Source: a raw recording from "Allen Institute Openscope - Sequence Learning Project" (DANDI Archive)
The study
Head-fixed mice on a running wheel passively watched three 2 s natural movie clips (A, B, C) while two-photon microscopy imaged four visual cortical areas at two depths each. Random-order sessions came before and after training on the fixed sequence A-B-C. The study asks whether cortical neurons come to predict a learned sequence.

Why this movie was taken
One of many recordings, not chosen for what it shows; a random-order session with grey screens, after 5 training sessions on record. Awake female mouse 703102, 149 days old, Cux2-CreERT2;Camk2a-tTA;Ai93(TITL-GCaMP6f); lateromedial visual cortex (LM), 157 µm deep, 54 min into the session. GCaMP6f in upper-layer excitatory neurons brightens when a cell fires. Left: fluorescence, fixed contrast. Right: same field, dF/F against each pixel's median in this clip, 0% black to +56% white; flickering speckle is noise. Pixels 1.19 µm; 142 frames, about 0.42 s apart, each averaging 4 raw frames; smoothed, motion-corrected by the authors. Onsets (s): B -1.3, 0.7, 14.8, 18.8, 24.8, 28.8, 36.8, 44.8; A 2.7, 6.8, 10.8, 22.8, 26.8, 32.8, 34.8, 40.8, 52.8, 54.8, 56.8, 58.8; C 8.8, 20.8, 38.8, 42.8, 46.8; grey 4.8, 12.8, 16.8, 30.8, 48.8, 50.8. Running (cm/s, 3 s means): 1, 7, 11, 5 over 3-15 s; 9, 1 over 36-42 s; otherwise 0.

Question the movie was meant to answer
Which cells change fluorescence, when, and is there any relation to the clips, grey screen or running?

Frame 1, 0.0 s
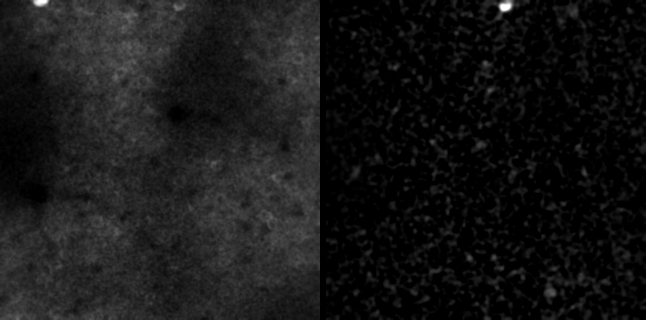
This is upper-layer LM, a higher visual area that receives input from primary visual cortex, in an awake mouse. Its Cux2-lineage excitatory neurons carry GCaMP6f. When a neuron spikes, calcium enters through voltage-gated channels, binds the sensor and brightens the soma, then decays over several hundred milliseconds, so each frame sums spikes rather than resolving them. Several somata appear as faint rings because the sensor fills cytoplasm but is largely excluded from the nucleus. The haze between them is neuropil, the pooled signal of dendrites and axons. Round dark gaps are probably vessels in cross-section, and the broad dim zones probably lie beneath surface vessels. The recording tests whether cells follow particular clips, grey screen or running; random order removes the trained sequence.

The mouse is still and clip B has been on for about 1.3 s. Activity is sparse: one ring-shaped soma at the top edge of the field is far above its own median, so it has probably just fired a burst. A weaker spot in the lower field may be a second cell. The brightest soma, near the top corner, barely registers in dF/F, so it is near its usual level; high sensor content or sustained calcium could explain that. One frame cannot link the active cell to B.

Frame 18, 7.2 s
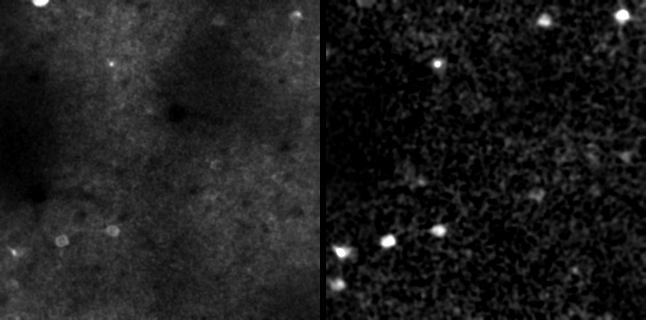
The LM network moves from sparse firing late in each B to a larger coactive group as the mouse starts to run. The top-edge cell fires again at 2.1 s, 1.4 s into the next B, and the weak lower-field spot returns at 0.4 and 2.5 s, so both are probably driven by late B. At 2.9 s, just after B ends, about four mid- and lower-field sites light up together, and at 3.4 s a mid-field and an upper-left soma are modestly up, 0.7 s into A. Grey is then quiet until two lower-left somata become active at 5.9 s. A third, at the lower-left edge, is bright by 6.7 s, when the brightest soma also rises a little above its baseline. By 7.2 s, 0.4 s into A, one of the first two is dimmer, the other brighter, and about five further sites are bright, with a rise of a few percent in the neuropil.

A alone is a poor explanation for this group: most of its cells were silent early in the previous A, and the lower-left ones began in grey. Running often raises visual cortical gain, although whether disinhibition causes it is disputed (PMC5030095), so locomotion or arousal, alone or combined with A, fits better. The grey-to-image transition could also contribute, and running can shift the focal plane, so some weak rings need caution.

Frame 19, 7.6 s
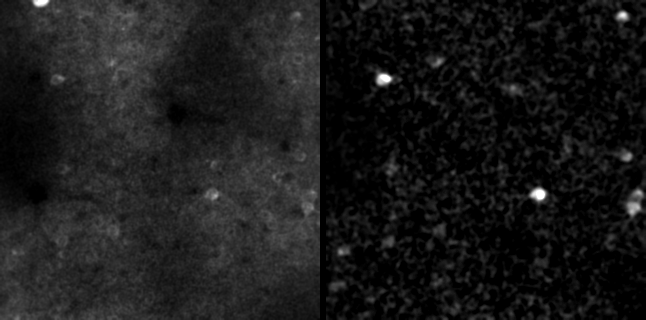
Activity passes from one small set of LM neurons to another within a single 0.42 s sample. The two lower-left somata and the site near the upper left fall close to baseline, and the other early responders dim or disappear. Meanwhile an upper-left soma that was silent a frame ago fires, a mid-field cell rises from a faint signal to a strong one, and a pair near the far edge lights up. The early cells have probably stopped spiking, leaving calcium to be cleared and GCaMP6f to unbind; a drop this steep suggests brief bursts.

The new set is not random. The same upper-left and mid-field somata, and one of the far-edge pair, were weakly up at 3.4 s, 0.7 s into the previous A, when the mouse was almost still. Now, 0.8 s into A, they fire roughly two to three times more strongly. A steady locomotor drive should hold the same cells active, so content in A probably selects these cells while running may enlarge their responses. Vessels and the brightest soma look unchanged, which argues against a large focal shift but not a small one.

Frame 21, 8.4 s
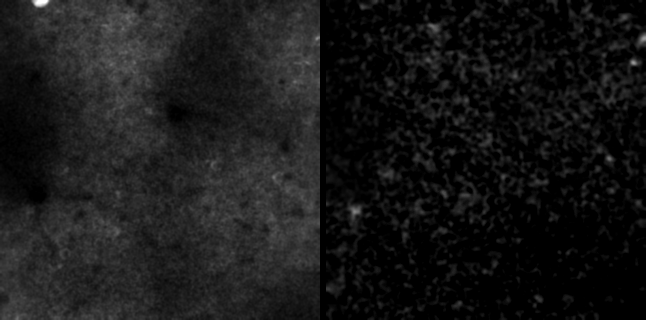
The coactive LM group falls silent together, so the response was a short volley. By 8.0 s the upper-left and mid-field somata and the far-edge pair have lost nearly all their signal, and none recovers by 8.4 s, 1.6 s into A. Spiking has probably stopped, letting calcium and the sensor relax. Only weak sites remain: one beside the lower-left vessel, faint in both samples, and small spots at the far edge that appear only now, too weak to call firing.

The mouse is still running, with its highest mean speed just ahead, so running alone does not sustain these cells. Brief drive from particular moments of A, perhaps ended by local inhibition, remains possible.

The collapse need not involve the optics. In GCaMP6f mice, somatic signals halve in about 0.15 to 0.35 s on average after a visual response (PMC4177405), so a cell that stops firing can lose most of its signal between samples, and the cells active at 2.9 s did so with the mouse still. The lower-right tissue has sunk slightly below its median while the upper field is slightly above it, a gradient of about 4% that leaves a small running-related tilt possible, but this is too small to account for cells that had risen by 35 to 85%.

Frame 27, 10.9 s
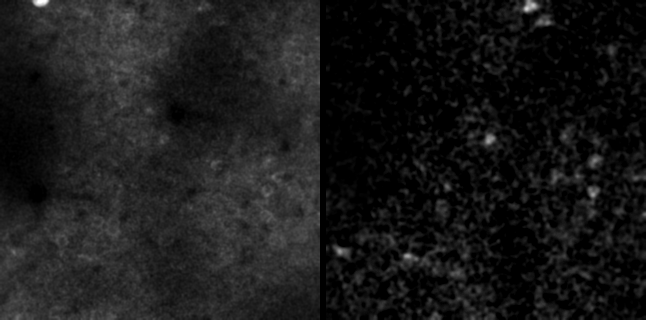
LM cells now fire in succession rather than as a volley, while C plays and mean running speed peaks. At C onset (8.8 s) nothing is clearly active. A mid-field soma flares at 9.3 s and is almost gone at 9.7 s, when an upper-left soma becomes bright. That soma, about 12 µm or more from any earlier upper-left responder, stays strong through 10.1 s, then fades by 10.9 s, a course that fits GCaMP6f decay after a burst. A lower-central soma joins at 10.1 s, as does the lower-left-edge soma that fired around the end of the last grey; the first fades more gradually than the second.

Staggered onsets suit cells driven by different moments of C, but one showing cannot establish that.

At 10.9 s several weaker sites appear, including a top-edge pair. One of that pair was faintly up at 10.5 s, before A, while the other had fired 0.4 s into the previous A, so late C and the start of A may both contribute. Lower tissue, dark at 8.4 s, has risen while the upper left has sunk, which is compatible with slight running-related tilt, so the weak rings need caution.

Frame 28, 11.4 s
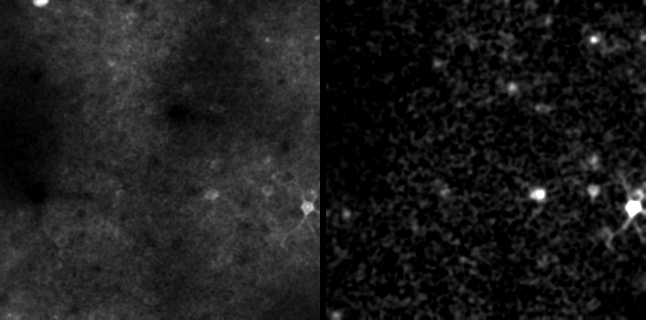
One LM neuron at the far edge fires a strong burst 0.6 s into A. It was at baseline at 10.9 s, and now its soma exceeds the dF/F range and several dendrites stand out. Backpropagating spikes open calcium channels in dendrites as well as the soma, so the branches probably lit up with the burst. A fainter ring beside it may be a second active cell. A mid-field soma also rises sharply, with weaker new sites toward the top.

The top-edge pair, the central soma and the two lower-left cells have faded, so the active set has turned over again. A wedge-shaped soma between the two bright cells persists in place, which argues that local focus held and these are real responses, although a shift bringing dendrites into plane could add to the far-edge signal.

The mid-field soma and the far-edge pair are the same cells that fired 0.8 s into the previous A, and the mid-field soma and the now-bursting far-edge neuron were weakly up 0.7 s into the A before that, when the mouse was almost still. Three showings at the same moment support drive by early A content; the two stronger ones came during running, which may set their size.

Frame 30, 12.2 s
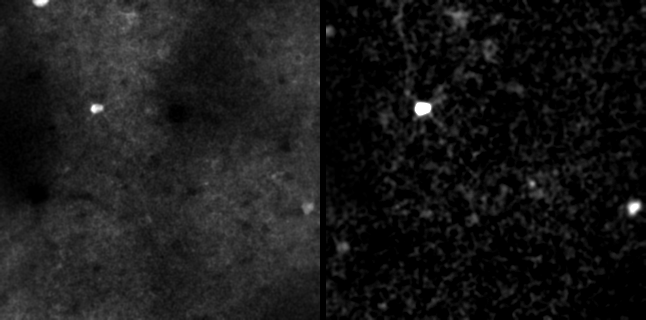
Strong firing in LM moves from the far-edge neuron to an upper-left one as A runs from 0.6 to 1.4 s. The upper-left soma first rises at 11.8 s and exceeds the dF/F range by 12.2 s, so it probably fired a sustained or accelerating burst. A faint thin process running from it toward the top edge is probably a dendrite filling with calcium.

The far-edge cell's dendrites fade by 11.8 s, while its soma stays strong and dims only by 12.2 s. Thin dendrites generally clear calcium faster than somata, so this fits recovery after a burst. The mid-field soma declines over both samples, while the wedge-shaped soma is gone within one; a brief response would do that, although lower-right tissue has darkened slightly again and some defocus is possible.

This upper-left soma is a third cell. The one that fired in the previous A lies well to its side, and the one that fired in C is about 25 µm away, so LM handed A from an earlier-firing upper-left neuron in one showing to a later-firing one in the next. Running accompanied every strong burst so far.

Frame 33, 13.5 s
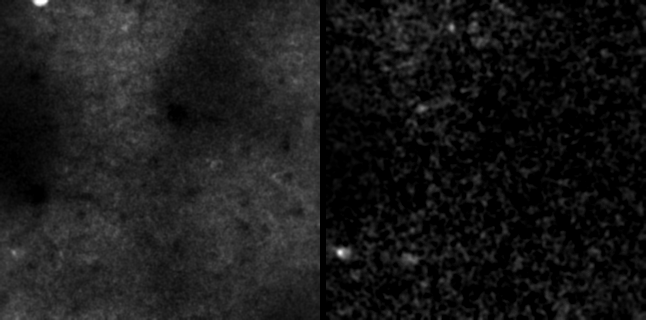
The strong A-period bursts wind down as the clip gives way to grey at 12.8 s, leaving sparse firing. The upper-left soma stays above the dF/F range at 12.6 s but is already dimmer in raw fluorescence, then falls step by step to a trace by 13.5 s. Its fine processes vanish first. This graded course looks like calcium clearance and GCaMP6f unbinding after a burst that ended before grey, so grey probably did not stop it. The far-edge soma decays earlier, to near baseline by 13.0 s.

A lower-left soma rises at 12.6 s, before grey, peaks at 13.0 s and fades. A central-left soma appears only at 13.0 s, and the lower-left-edge soma brightens at 13.5 s, 0.7 s into grey. This last cell also fired near the end of the previous grey and in the middle of C, so its timing fits neither clip offset nor one image, and running accompanied all three events. Running slows on average here, so reduced locomotor drive could also contribute to the quieting.

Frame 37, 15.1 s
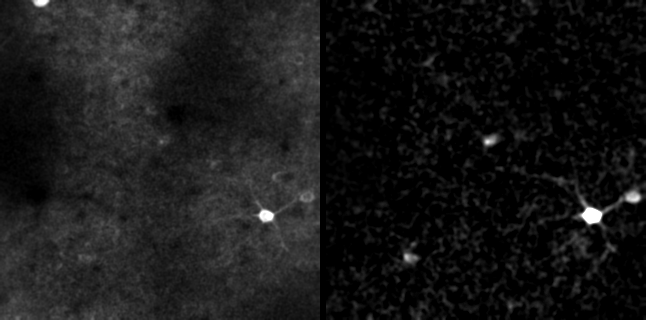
LM falls almost silent during grey, then one neuron fires a powerful burst just after clip B begins at 14.8 s. The lower-left-edge soma loses most of its signal by 13.9 s, as expected a few hundred milliseconds after a brief burst. A far-edge ring-shaped soma brightens in the sample labelled 14.7 s; each sample averages about 0.42 s, so this may already include the start of B or may be firing late in grey.

By 15.1 s, 0.3 s into B, its neighbour goes from baseline beyond the dF/F range, with several dendrites radiating from it. Backpropagating spikes probably carried calcium entry into these branches; little change in surrounding tissue makes defocus an unlikely explanation. One dendrite reaches toward the ring-shaped soma, but this may be overlap and does not show a synapse. A mid-field soma also brightens, as does the lower-left soma that was active around grey onset.

Visual onset drive fits four cells rising together, but spontaneous firing remains possible. Running is slowing or ending, so a burst this strong does not need peak locomotion.

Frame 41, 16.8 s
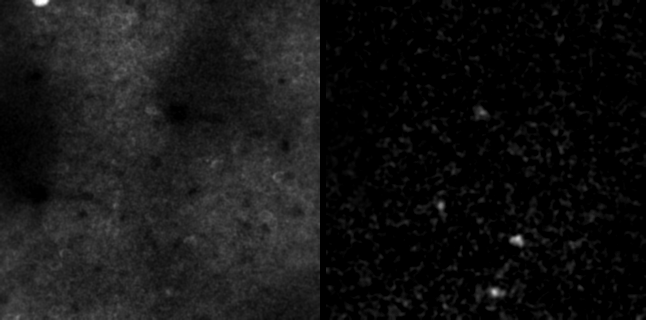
The burst at B onset ends quickly, and LM passes through mid-B cells to a small group as the clip finishes. By 15.6 s the far-edge neuron's dendrites have faded into the background, while its soma, already about half as bright in raw fluorescence, still exceeds the dF/F range. It is weak at 16.0 s and a trace at 16.4 s. As in the earlier A burst, thin dendrites with high surface-to-volume ratio probably export calcium faster than the soma. This course fits one brief burst rather than firing throughout B, perhaps with adaptation or local inhibition limiting it.

The top-edge cell brightens at 16.0 s, 1.2 s into B, the third B in which it has fired at about this stage. A compact spot flashes near the upper far edge in the same sample and is fading by 16.4 s; it is too small for a typical soma, so probably a dendrite seen end-on.

At 16.8 s four modest sites appear in the mid and lower field. Grey is only just beginning, too early for a visual response to it. The same four positions lit together at 2.9 s, just after an earlier B ended and A began, so the end of B drives them better than spontaneous firing explains. The mouse is now still on average, so running is not needed for these signals.

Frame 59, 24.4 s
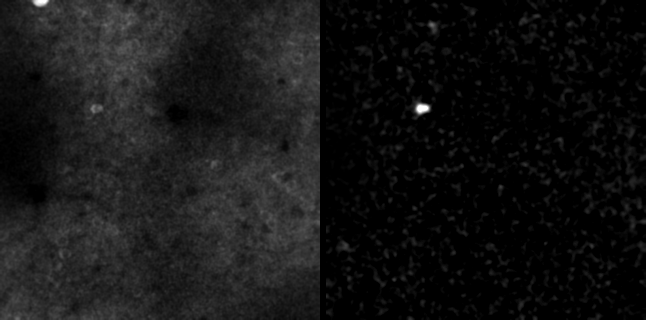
With the mouse still, LM neurons fire at the same moments of A, B and C as they did earlier, so neither running nor chance explains this activity well. The four end-of-B sites fade at grey onset, and grey is nearly silent. At 18.9 s, 0.1 s into B, the far-edge neuron that burst at the previous B onset does so again, with bright dendrites and its ring-shaped neighbour; it stays beyond the dF/F range to 19.8 s. At 21.0 s, just after B gives way to C, the end-of-B group returns, one lower-field soma strongly, while a mid-field soma also flares; this same mid-field soma fired early in the previous C. At 21.9 s, 1.1 s into C, the upper-left soma of the earlier C fires in the same place, with another nearer the top.

A then runs through familiar cells: the wedge-shaped soma at 23.1 s (0.3 s in), the early upper-left soma with a trace of the mid-field one at 23.6 s (0.8 s), and the late upper-left soma at 24.0 and 24.4 s (1.2 to 1.6 s). Each was last active at this stage of an A seen during running.

These are separate neurons in a fixed order, so LM probably represents each clip as a sequence of brief, cell-specific responses.

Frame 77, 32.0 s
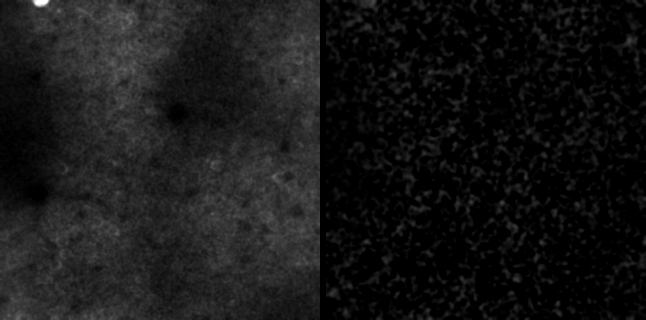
LM neurons keep repeating at matching moments of the clips while the mouse stays still. The late-A upper-left soma of 24.4 s is silent by 25.7 s, then brightens again in the same place at 28.2 s, 1.4 s into the next A, though more weakly. The early-A upper-left soma precedes it at 27.3 to 27.8 s.

The end of B recruits its own group. Four mid- and lower-field somata are up at 26.9 s, only 0.1 s into A, and three of these positions brighten again at 30.7 s, 1.9 s into the next B and just before grey. They are the cells that lit at 2.9, 16.8 and 21.0 s, so the group has now followed B into A, grey and C alike, and neither the following clip nor grey onset explains it.

Early B drives its cells less reliably: the far-edge neuron responds modestly at 25.2 s and not in the next B, when its ring-shaped neighbour and the lower-left soma are weakly up at 29.0 s. A separate upper far-edge ring follows at 29.4 s. Grey is not wholly silent: a small far-edge site lights at 31.1 and 31.6 s, 0.3 to 0.8 s in, before the field goes quiet by 32.0 s.

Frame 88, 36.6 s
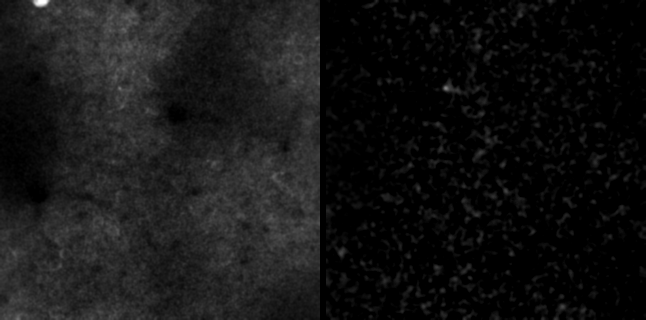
LM neurons repeat their firing in two back-to-back A clips, with the mouse still, although the strength varies. The early-A upper-left soma brightens at 33.7 s and 35.8 s, 0.9 and 1.0 s in. The mid-field A soma is barely up in the first showing but exceeds the dF/F range at 35.3 s in the second.

Other cells follow the A onset. A compact upper spot and an upper site near it rise at 32.8 s and persist at 33.2 s, as they did 0.4 s into the first running-period A and at 23.1 s, and the wedge-shaped soma joins at 33.2 s. In the second A the spot is faint, but a far-edge soma exceeds the range at 34.9 and 35.3 s, 0.1 to 0.5 s in. That soma was weakly up early in three previous A showings, so early A is a better explanation than the end of the preceding clip or spontaneous firing.

The brightest soma also rises clearly at 32.8 s, as grey ends, and fades over about a second; it rose at the end of an earlier grey, at 6.7 s. Late A adds small upper-central sites at 34.5 s.

By 36.6 s LM is nearly silent; any running beginning in this period has not visibly raised activity.

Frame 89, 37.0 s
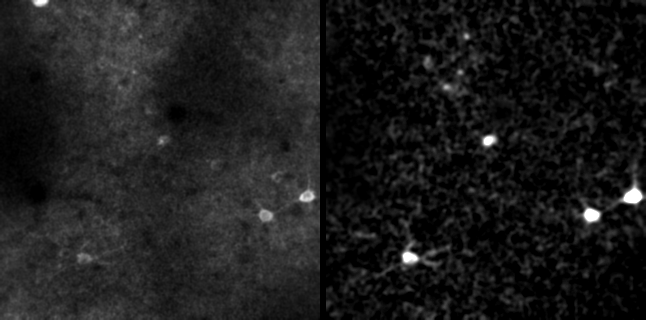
LM switches from near-silence to a synchronous volley within one sample, 0.2 s into clip B. At least four somata go from baseline beyond the dF/F range: two neighbours at the far edge, one mid-field and one lower-left. The lower-left cell lights up several dendrites and the outer far-edge cell a process toward the top edge, so strong bursts probably carried calcium entry into their branches. Vessels stay in place, and defocus would not explain so selective a change. A rise of 2 to 4% in the surrounding tissue could be neuropil activity or a small movement artefact.

These are the same four cells that rose together 0.3 s into B at 15.1 s. That B followed grey and this one follows A, so a response to early B fits better than A offset. A label of 0.2 s is feasible because the sample averages about 0.42 s.

Subsets of the four also answered B onset with the mouse still: the far-edge pair at 18.9 s, strongly, and one or two cells at 25.2 and 29.0 s. The mouse runs on average here, so locomotor gain may have brought all four above threshold together, but one volley cannot separate that from ordinary variation between showings.

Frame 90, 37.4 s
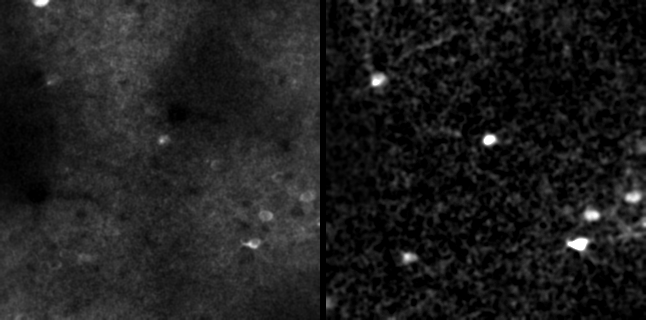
LM's onset volley breaks up within one sample, and a second set of cells fires 0.6 s into B. The far-edge pair and lower-left soma dim but keep clear signal, while their processes largely vanish, the dendrite-first recovery seen after earlier bursts. The mid-field soma stays above the dF/F range and similarly bright in raw fluorescence, so it probably kept spiking or fired later within the volley.

Meanwhile a wedge-shaped soma just below the far-edge pair goes from baseline beyond the range, and an upper-left soma rises, a close neighbour of the one that fires in A. Fine branches and a bright spot at the far edge probably belong to a cell mostly outside the field. The soma below the pair was weakly up 0.8 s into B at 15.6 s and 0.6 s into B at 29.4 s, so it probably follows this moment of B, now several times more strongly. Running on average here may have raised its gain.

Tissue brightness stays a few percent up, so slight movement or neuropil activity may add to weak signals, but the unchanged mid-field soma and the vessels' positions argue against a focal shift as the main cause.

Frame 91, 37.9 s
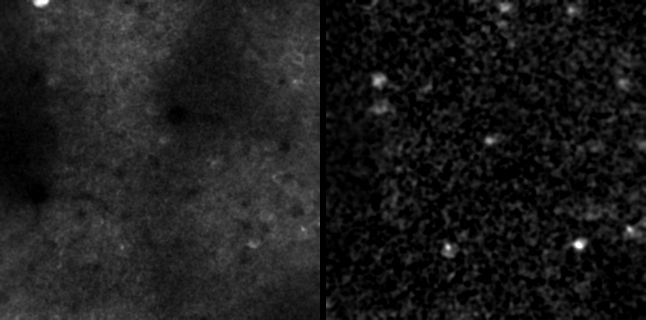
LM's early-B volley has largely run its course by 1.1 s into the clip, leaving weaker, scattered activity. The far-edge pair and the lower-left soma have lost nearly all their signal, and the mid-field soma has fallen to a weak remnant. The wedge-shaped soma and the upper-left soma dim but remain clear, as expected if they fired later than the pair and calcium is still being cleared.

New activity is modest: a lower-central soma rises, a faint site appears just below the upper-left soma, and others appear near the top edge. One of these is the top-edge cell, again 1.1 s into B, where it fired in most earlier showings of this clip. A compact spot sharpens where the far-edge branches were, probably a dendrite or part of a cell at the edge.

The pair's decline over two samples is ordinary for GCaMP6f: cells that fired with the mouse still lost as much in a single sample, for example after 23.1 s. Tissue stays a few percent brighter than usual during this run, so slight focal change cannot be excluded for the faintest sites, but it is not needed to explain these losses.

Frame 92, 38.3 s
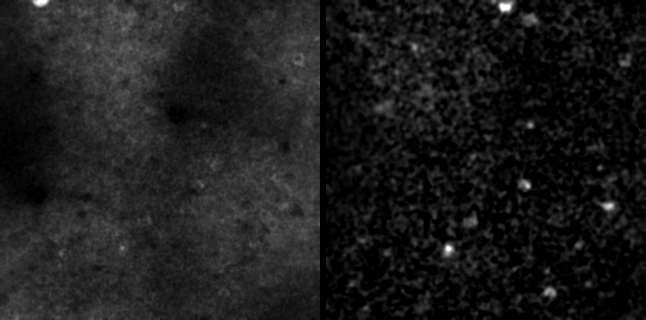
LM passes from early-B cells to a new, scattered set 1.5 s into the clip, so the drive has probably moved on rather than ended. The wedge-shaped soma falls to a trace and the upper-left and mid-field somata drop into the background, while the weak site below the upper-left soma lingers. The lower-central soma, already up at 37.9 s, strengthens, and the top-edge cell climbs beyond the dF/F range, so both probably kept firing.

New mid- and lower-field somata brighten: a ring-shaped cell, one toward the far edge with a short process, probably a proximal dendrite, and a weaker one lower down. Three of these sites have a history at this stage of B. The top-edge cell fired at 0.0, 2.1, 16.0 and weakly at 20.2 s, the far-edge one with the process at 16.0 and 20.2 s, and the lower one at 0.0, 0.4 and 2.5 s, all with the mouse still. Late-B content therefore drives them, and running is not required.

The upper-left tissue has risen about 5% while the far side has fallen back, a gradient like those in the earlier run. Slight tilt or defocus could therefore have exposed some weak rings.

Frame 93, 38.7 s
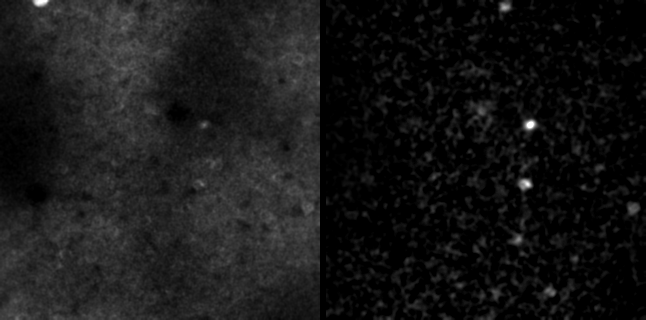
LM ends clip B with a few mid-field cells still active while most of its late-B set drops out, 1.9 s into the clip and just before C, so C is unlikely to be the main cause. A compact site beside the central vessel, faint at 38.3 s, climbs beyond the dF/F range and now stands out in raw fluorescence. Its two-step rise suggests accelerating spiking. It is smaller than the ring-shaped soma below it, so it may be the cap of a soma or a dendrite seen end-on. That ring-shaped soma stays bright, so it probably kept firing.

The top-edge cell dims, as expected after a burst. The lower-central soma and the far-edge one with the short process vanish within one sample, which GCaMP6f allows once spiking stops, since cells have done the same with the mouse still. The rise in upper-left tissue has also flattened, so the brief tissue change of this run is ending.

The compact site was also up at 0.4 and 2.5 s, 1.7 and 1.8 s into two earlier B showings. A weaker site in the lower mid-field belongs to the group seen at the end of nearly every B so far. These positions match, so late-B drive is now well supported.

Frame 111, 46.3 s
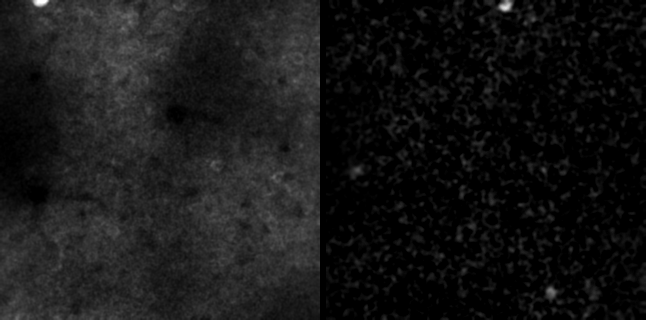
LM neurons again fire at matching moments of repeated clips, and this interval gives the strongest case yet for content tuning. One upper-left soma exceeds the dF/F range at 39.5 to 40.0 s and 43.8 to 44.2 s, peaking 1.0 to 1.2 s into two C showings, and is silent between. It is the soma that fired at this stage of both earlier Cs, so it has answered every C. The four Cs followed A, B, B and A, so visual content explains the firing better than learned prediction. It fires strongly with running slow or over, so fast running is not required.

B repeats too. At 39.1 s, 0.3 s after it ends, two end-of-B sites are up again, with a strong top-edge neighbour. In the next B only the mid-field onset cell is clearly up at 45.0 s, joined by a close neighbour at 45.4 s; at 46.3 s, 1.5 s in, the top-edge cell and a lower-field soma return where they were active late in previous Bs.

A at 40.8 s recruits its mid-field and early upper-left somata only weakly. Several sites brighten at 42.1 and 42.5 s, but one of them was last active in grey at 31.1 s, so late-A drive is unconfirmed.

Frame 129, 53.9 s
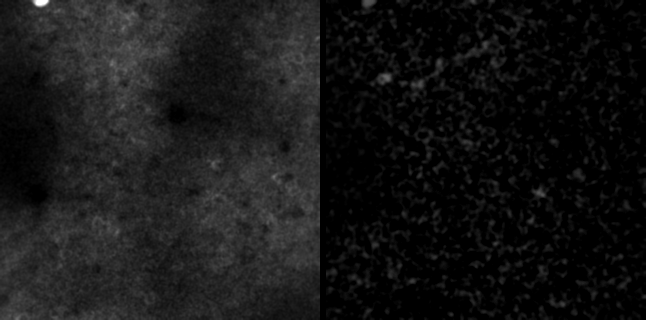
LM runs through its usual cells to the end of C, then falls mostly quiet through two grey screens while one neuron fires a very strong burst with the mouse still. The end-of-B group lights at 46.7 to 47.1 s and is gone by 47.5 s. The mid-C upper-left soma is weak at 47.5 s and strong at 48.0 s, 1.2 s in, its fifth C in five. A mid-field group begins at 48.8 s and peaks at 49.2 s, 0.4 s into grey, so late C, C offset or grey could drive it.

The brightest soma, at the top edge, starts to rise at 49.6 s, 0.8 s into grey, and by 50.1 s far exceeds its own median, with long dendrites lit that spread further at 50.5 s. It was at baseline at 48.8 s. Smaller rises came late in two earlier greys (6.7 s and about 32.8 s), and none began in a clip, so the cell may be linked to grey or to the absence of pattern rather than firing at random. Its dendrites have faded by 50.9 s, but the soma declines to a trace only by 53.9 s. Prolonged spiking, or calcium buffering by abundant sensor, could explain this. Such a large rise makes high sensor content likelier than saturating calcium as the cause of its bright baseline.

In A, the mid-field soma fires clearly at 53.4 s, 0.6 s in, and the upper-left one weakly to 53.9 s.

